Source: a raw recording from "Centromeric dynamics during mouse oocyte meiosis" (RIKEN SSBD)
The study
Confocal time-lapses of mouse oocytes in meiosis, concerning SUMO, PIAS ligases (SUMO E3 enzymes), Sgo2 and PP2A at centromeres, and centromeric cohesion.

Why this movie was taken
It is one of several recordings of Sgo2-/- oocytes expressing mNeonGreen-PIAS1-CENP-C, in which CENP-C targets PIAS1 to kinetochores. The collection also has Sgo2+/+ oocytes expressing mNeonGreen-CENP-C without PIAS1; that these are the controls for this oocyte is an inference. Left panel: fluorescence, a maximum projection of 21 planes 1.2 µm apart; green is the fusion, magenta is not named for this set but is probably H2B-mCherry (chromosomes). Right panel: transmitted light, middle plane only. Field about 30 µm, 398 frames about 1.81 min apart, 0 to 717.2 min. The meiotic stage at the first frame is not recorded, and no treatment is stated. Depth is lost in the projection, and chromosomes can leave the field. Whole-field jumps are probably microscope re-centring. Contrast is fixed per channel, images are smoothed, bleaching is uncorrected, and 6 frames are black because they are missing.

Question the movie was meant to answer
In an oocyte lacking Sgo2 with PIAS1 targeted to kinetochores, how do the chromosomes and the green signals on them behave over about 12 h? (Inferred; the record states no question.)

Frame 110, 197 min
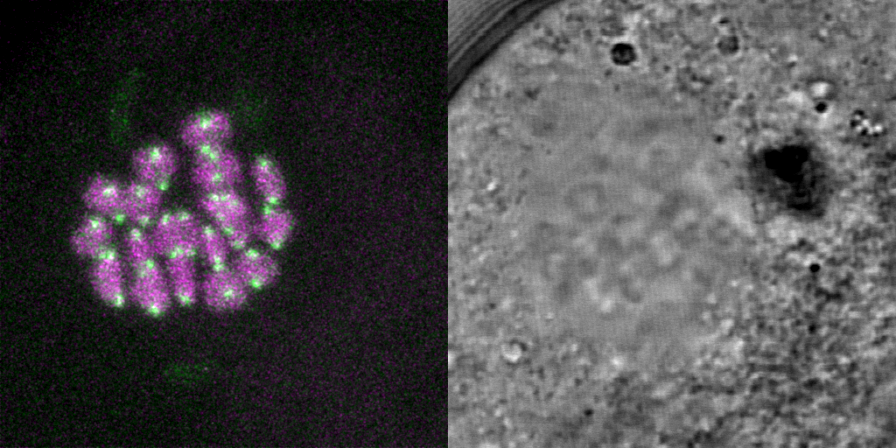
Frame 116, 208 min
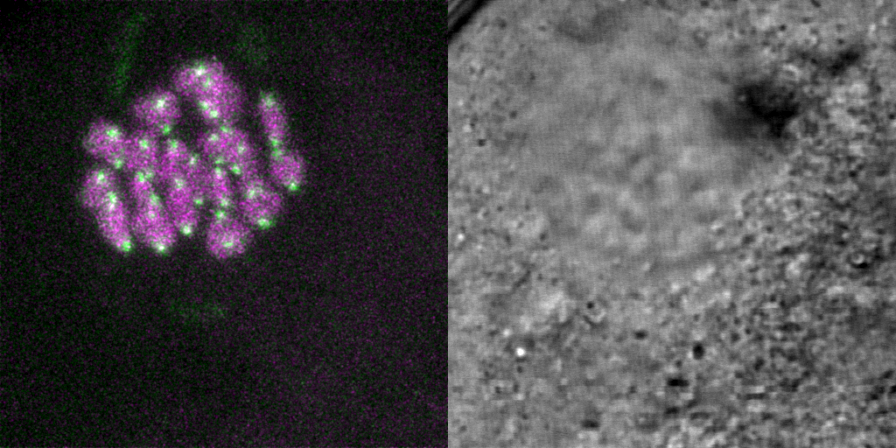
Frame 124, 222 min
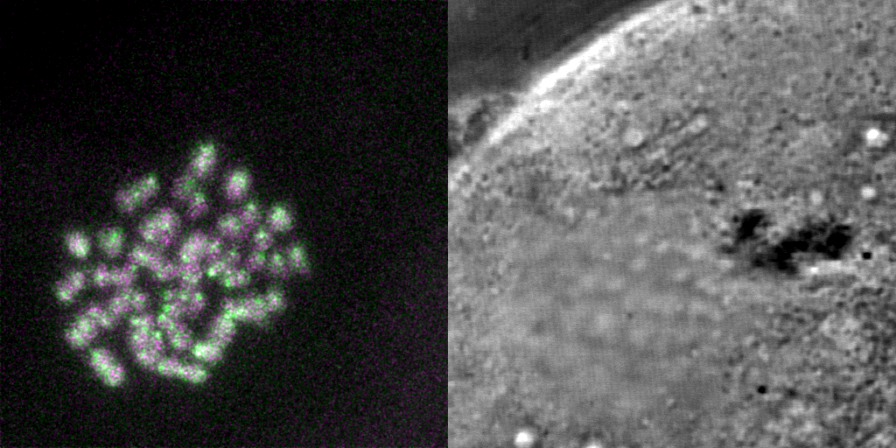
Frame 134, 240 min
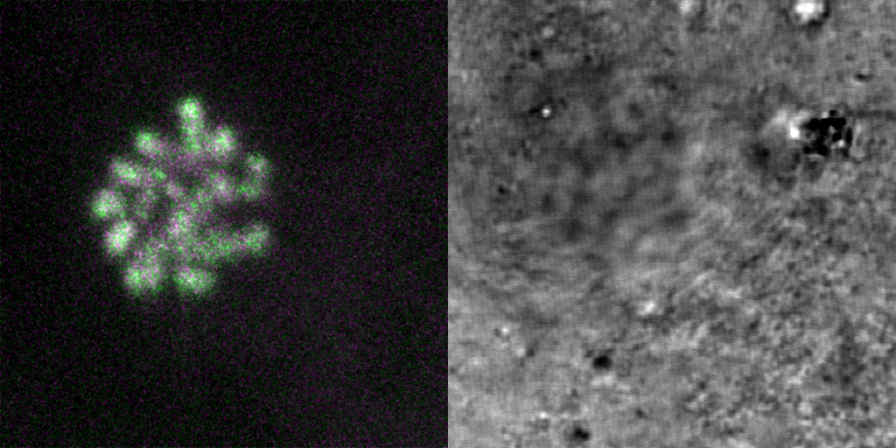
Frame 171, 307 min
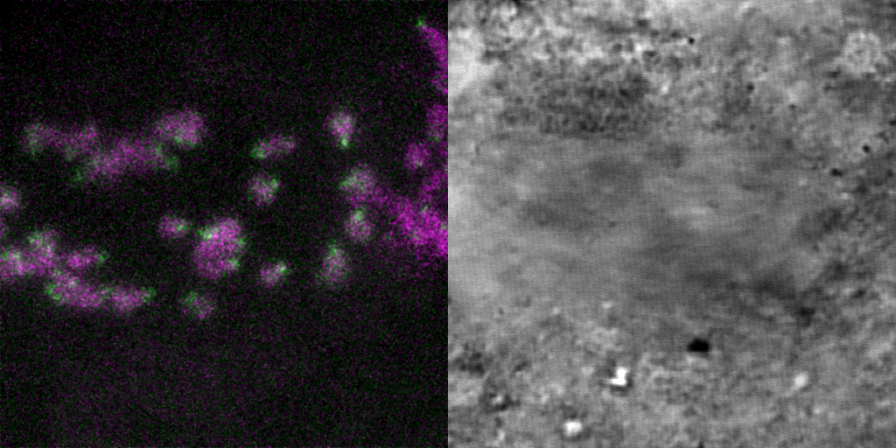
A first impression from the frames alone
Kinetochore-targeted PIAS1-CENP-C floods the chromosome arms at anaphase I and withdraws about an hour later. Seen: the fusion is in discrete foci on intact bivalents until about 213 min. By 222 to 224 min it covers most of the chromatin, it stays there through the clump stage (240 to 266 min), and it is mostly back in edge foci by 293 to 307 min. The timing matches the low-Cdk1 window between the two divisions, which is an inference. The notes record one CENP-C-only Sgo2+/+ oocyte that kept discrete foci. PIAS proteins carry a DNA-binding SAP domain (established), so dephosphorylation could let the PIAS1 part bind arm chromatin. If so, SUMO ligase activity is not confined to kinetochores while cohesin is being cleaved, which affects how the tethering experiment is read. Blur and loss of Sgo2 are alternatives.

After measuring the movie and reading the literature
Kinetochore-targeted tag coats whole chromosomes between meiotic divisions
In four of four filmed mouse eggs, a fluorescent enzyme meant to stay at kinetochores also coated the chromosome arms as the first meiotic division began, and in the three that could be followed it left about 75-80 minutes later; one of one control egg with the tag but no enzyme also gained arm signal, more slowly and not on a lagging chromosome.

What is missing comes first. There is no CENP-C-only Sgo2-/- movie, no single planes and no Cdk1 or SUMO readout, so what drives this effect is untested. One background-free measurement also failed numerically.

What is seen is firm. In all four of four Sgo2-/- oocytes expressing PIAS1-CENP-C, green sits in kinetochore foci until anaphase I and then spreads along the arms. In the main movie arm green/red doubles by 7-12 min, stays about 2.2-fold up through the clumped stage and falls by half at 74 min; the other two oocytes that stay in view fall at 80 and 81 min. Far from any focus, green itself rises 1.4- to 1.9-fold across the four by 6-8 frames. Part of the ratio rise is falling red, and green dips slightly during the first two or three frames. Loading therefore follows the start of separation.

Could the maximum projection have made it? It probably exaggerates the loss of focus contrast in the clump. It does not explain individually resolved arms filling, nor total green/red doubling, which artificial blur leaves unchanged.

The one CENP-C-only Sgo2+/+ oocyte filmed through anaphase I narrows the first interpretation. Its arms gain signal too: tips away from foci reach 0.22-0.30 of red, against 0.09-0.10 before and at most 0.20 under heavy blur. In that oocyte neither PIAS1 nor loss of Sgo2 was needed. But the control also speaks against a simple CENP-C story. Its green rises only 1.35-fold by 7-12 min, against 1.5-1.8-fold with PIAS1, and climbs mainly as chromosomes compact. Its single lagging chromosome gains essentially nothing (0.03-0.10, at matched red). So loading is not on all chromatin, and position in the spindle, or focus, may matter. With one control, differing in genotype and session and ending before withdrawal, I put CENP-C as main cause at 45% and a PIAS1 contribution at 50%.

The nearest opened precedent is Repo-Man, which jumps to bulk chromatin at anaphase when Cdk1 falls. What is left as new is a CENP-C fusion doing so in oocytes at anaphase I and, with PIAS1, leaving before the next division. The same kind of reporter has been filmed through these divisions without arm signal being mentioned in the passages I read. The source paper could not be opened.

Practical point, limited to the oocytes counted: PIAS1-CENP-C was not confined to kinetochores after anaphase I. Whether its ligase acts on arms is unknown. Needed: CENP-C alone in Sgo2-/-, free mNeonGreen, single planes, endogenous CENP-C staining at telophase I, and Cdk1 inhibition in metaphase.

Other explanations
1. PIAS1 part (for example its SAP domain) adds or dominates. FOR: faster and larger absolute rise; arm/focus higher before (0.21-0.27 against 0.13) and after; total green/red plateaus by about 12 min while the control still climbs. AGAINST: 1 of 1 CENP-C-only oocyte also loads. Sole cause about 15%; added contribution about 50%. Genotype, session, expression and display differ, so this cannot be separated.
2. Loss of Sgo2 required. AGAINST: the Sgo2+/+ oocyte loads. About 5%; an enhancing effect is untested.
3. Blur, clump overlap or projection as whole cause. AGAINST: resolved chromosomes fill (frames 124-128) and total green/red is blur-invariant. About 3% for PIAS1 oocytes; about 10% for the control, where signal is weak. It probably explains part of the lost focus contrast at 240-266 min.
4. Unspecific uptake of any exogenous mNeonGreen fusion at M-phase exit. No free mNeonGreen control. About 20%.
5. Falling red inflating the ratio. Contributes in both constructs, more in the control early; not sufficient, as far-from-focus green rises x1.4-1.9 in the four PIAS1 oocytes by 6-8 frames and x2.8 in the control by 12-14 frames.

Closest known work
Nearest opened: PMC3480639 (passages). Repo-Man disperses at mitotic entry and relocalises abruptly to bulk chromatin at anaphase onset after dephosphorylation. Same: timing and whole-chromatin pattern. Left as new: a CENP-C fusion doing so in mouse oocytes at anaphase I, with reversal before the second division.
PMC4703885 (opened): Cdk1 inactivation drives bulk targeting of RepoMan. Same: the mechanism inferred here. Differs: protein, cell type, described as irreversible.
PMC8629431 (opened): live mouse oocytes with eGFP-CENPC and H2B-mCherry through both divisions. Same: reporter type and stage. Differs: passages returned treat it as a kinetochore marker and none mentions arm signal; videos not viewed, so the effect may be visible there.
PMC13021935 (opened): a phosphomimetic change in M18BP1's CENP-C motif blocks CENP-A nucleosome binding; CENP-C called constitutively centromeric. Differs: centromere, not arms.
PMC1762334 (opened): PIASgamma in sister separation, human cells; passages do not describe PIAS arriving on arms.
Abstract only: PMC7438335, BAF regains chromatin at mitotic exit; PMC6679583, SUMO in C. elegans oocyte anaphase.

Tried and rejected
First measurement script returned nothing, replaced by a check. Background-free green-on-red slope failed numerically and is not used. Local background as a cytoplasmic-pool readout dropped: red background falls in parallel. Dropped: main-movie values after about 90 min, L5 after about 14 min. Last permitted movie opened for a later control stage but is metaphase. Blur and cross-talk tested, rejected as whole cause. My first version said the control's fold rise matched the PIAS1 fusion's; checks show that is true of the ratio but not of early absolute green, so I lowered the CENP-C-as-main-cause estimate from 70% to 45%.

